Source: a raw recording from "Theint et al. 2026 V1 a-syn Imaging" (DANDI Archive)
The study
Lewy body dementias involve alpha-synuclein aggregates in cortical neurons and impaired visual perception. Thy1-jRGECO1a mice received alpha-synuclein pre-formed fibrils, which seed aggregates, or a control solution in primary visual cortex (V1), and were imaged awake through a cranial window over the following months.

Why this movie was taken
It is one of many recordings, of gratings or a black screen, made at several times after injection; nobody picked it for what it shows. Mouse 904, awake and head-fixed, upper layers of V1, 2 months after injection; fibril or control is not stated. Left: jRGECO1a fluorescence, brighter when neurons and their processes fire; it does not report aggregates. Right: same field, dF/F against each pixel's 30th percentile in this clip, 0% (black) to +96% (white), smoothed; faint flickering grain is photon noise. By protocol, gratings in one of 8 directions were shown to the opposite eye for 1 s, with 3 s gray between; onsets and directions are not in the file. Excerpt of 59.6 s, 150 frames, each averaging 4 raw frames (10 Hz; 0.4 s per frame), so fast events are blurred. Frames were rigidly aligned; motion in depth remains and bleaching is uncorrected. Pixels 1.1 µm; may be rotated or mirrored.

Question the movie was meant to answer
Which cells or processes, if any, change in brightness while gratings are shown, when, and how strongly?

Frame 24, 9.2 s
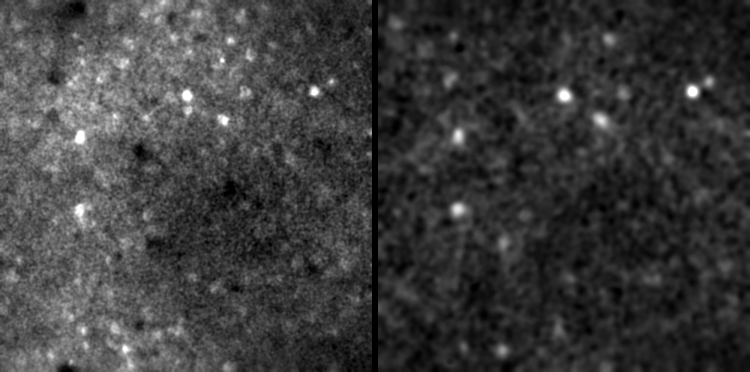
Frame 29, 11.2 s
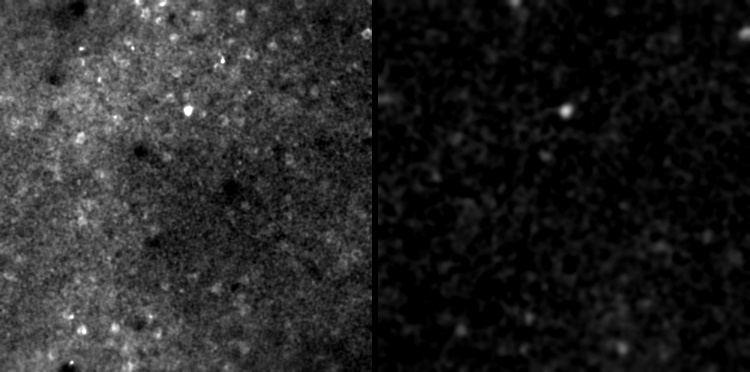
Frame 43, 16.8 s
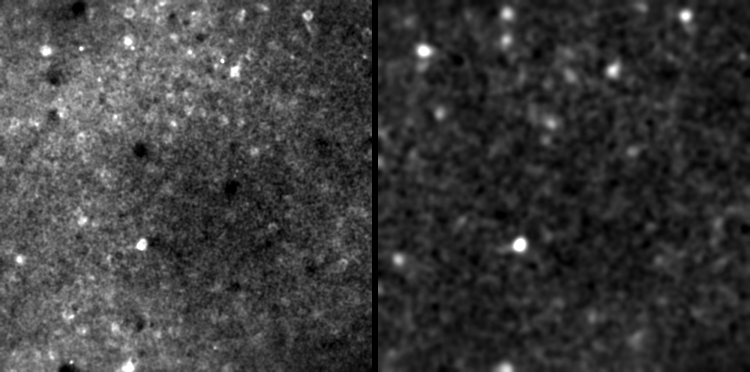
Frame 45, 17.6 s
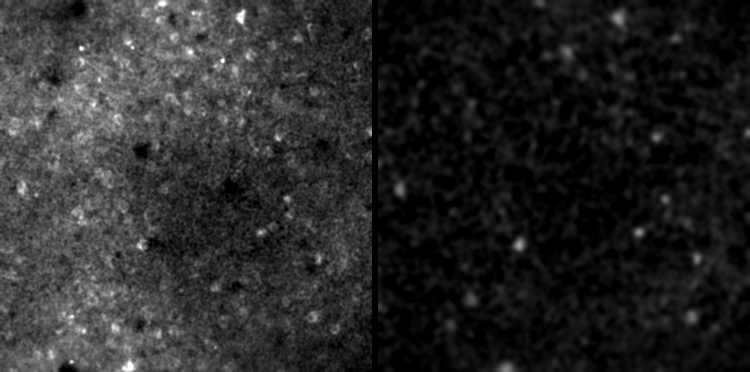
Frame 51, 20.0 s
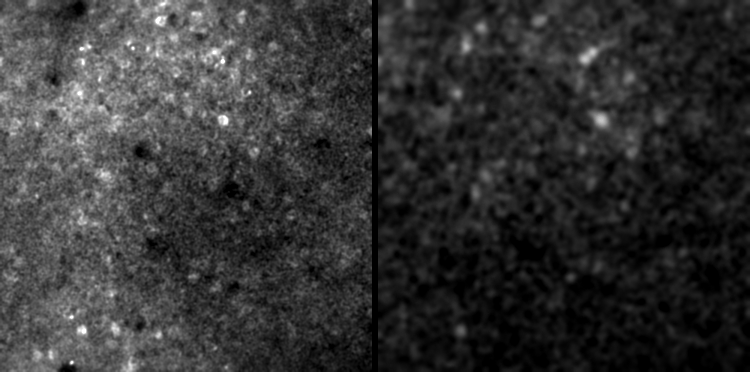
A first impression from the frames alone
Two distant neurons share a late slot in the 4 s cycle, often in the same cycle, after the population wave. Seen: the edge soma is up near 7.2, 11.2, 15.2 (weak), 19.2, 31.2, 39.2, 43.2 (weak), 47.2 and 51.2 s. The lower left soma is up near 6.8, 26.8-27.2, 38.8-39.2, 47.6, 50.8 and 58.8 s; the notes did not assign the 47.6 and 50.8 s events to it. Nearly all these events fall about 2.8-3.6 s into each 4 s, when neuropil is mostly low, and the two cells share the slot near 7, 39, 47 and 51 s. The edge cell fires in four consecutive cycles (7-19 s). If directions changed between trials, that suits a broadly tuned neuron set by time since the stimulus rather than direction. Inference: delayed offset firing, late reactivation, or an onset response if the main wave is not the onset. Shared running or pupil-linked drive is an alternative.

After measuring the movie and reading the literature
"Late" cells are probably answering the grating itself
Two neurons that seemed to fire late in each 4-second stimulus cycle do keep that time reliably, but an eight-trial repeat in their responses suggests, without proof, that this "late" slot is simply when the grating is on, making them ordinary visual responses.

What cannot be done comes first: grating onsets and directions are not in the file, so no response can be tied to a grating directly.

The timing the reader saw is real. Folded at 4.0 s, the edge soma is near zero for six bins and then averages 19, 35 and 40% in bins 6-8; 24 of its 27 frames above 20% fall there, in 11 of 15 cycles. The lower-left soma does this less strictly: 14 of 21 frames, 8 of 15 cycles. Motion, edge effects and light leak are too small, and the same processing of a black-screen movie yields 1-2 locked ROIs of 165. The two do not coincide beyond their shared slot (7 cycles against 5.9, p=0.22), and they are two of about 13 such ROIs.

Whether the slot is late depends on the hidden onset. A fixed order of eight directions would make responses recur every eight cycles. Mouse 408 shows this clearly (r=0.52, corrected p=.0005); the black-screen movie does not. With correction for choosing a bin, 3 of 4 other grating movies show it, but the present movie, over all 143 ROIs, does not (p=.087). It does in the late-slot cells (r=0.38, corrected p=.0095), and still without the named two (11 cells, 0.35, p=.019). The lower-left cell has r=0.83 (p=.008), the edge cell 0.67 (p=.06). No such repeat is found in bins 1-5, the supposed main wave. Late responses last about 1 s, like the grating. Matching to the other movies without this movie's repeat places onset at bin 7 by narrow cells and bin 5 by field brightness.

Several measurements weaken this. Only 7 of 13 late cells repeat well; 13 of 25 narrow locked cells peak outside the slot; in three movies the repeat extends beyond the response window or appears in gray-period cells, and mouse 598 shows none after correction. There are only seven cycle pairs.

My reading, at about 80%, is that the cells answer the grating while it is on, with direction-like selectivity shown for the lower-left cell and suggestive for the edge cell. That is what Thy1-jRGECO1a mice are known to show, and the indicator's 110-180 ms half-decay fits the abrupt fall (PMC6181368). Delayed reactivation as in PMC4537103 stays possible, about 10%. Running and pupil are untested. The source paper could not be opened, and the injected substance is not stated, so nothing here bears on alpha-synuclein.

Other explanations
1. Delayed offset or late reactivation (reader's main reading), about 10%. For: described in awake mouse V1 and selective (PMC4537103); most locked cells (30 of 43) peak outside the slot, 13 of them narrow. Against: a direction-like repeat would also be expected in the primary response, and none is found in bins 1-5; slot length about 1 s.
2. Broad tuning set only by time since stimulus, about 5%. For: edge cell active in 11 of 15 cycles and its lag-8 p is only .06. Against: its low positions 0 and 5-6 of 8 stay fairly low on repeat (4/4, 5/16, 12/25%); lower-left cell r=0.83. This can also coexist with the best explanation for the edge cell.
3. Running or pupil drive, about 3%: untestable, no behaviour record; would not readily give 4.0 s locking with an 8-cycle repeat.
4. Edge motion, focus, light leak or averaging, about 2%: too small, absent in the black-screen movie.
5. Special coupling between the two cells: not shown (p=0.22).

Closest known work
PMC6181368 (opened), the nearest: Thy1-jRGECO1a V1 cells give tuned responses to gratings in 8 directions, half-decay 110-180 ms. Same mouse strategy, area and stimulus class; differs in anaesthesia and 29 Hz imaging. Under the best explanation nothing is left as new.
PMC4537103 (opened): long-delayed selective reactivation in awake mouse V1 after a 0.05 s grating flash, lasting about 2 s. Closest to the reader's idea; differs in stimulus, and there an early response precedes it.
PMC7092962 (opened): two-photon grating responses by depth in V1; warns that artery dilation can dim neurons during stimuli.
PMC8397766 (abstract only): grating responses in V1 are stable across sessions.

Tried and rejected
- Onset from raw frame number: responses fall at different raw phases modulo 40 in each movie.
- Vessel-lumen light leak as a stimulus marker: no clear signal.
- Pair coincidence: p=0.22.
- Lag 8 over all ROIs of the main movie: weak (max 0.12) and p=.087 after correction.
- A clean split of narrow stimulus cells from broad gray cells: in earlier class tables the classes were defined by the chosen onset. Split by width alone, it is not clean in the main movie: 12 of 25 narrow cells in the slot.
- Alignment by broad-cell phase: uninformative.
- Papers on grating-suppressed cells: four searches (21, 26, 27, 31), no direct match.

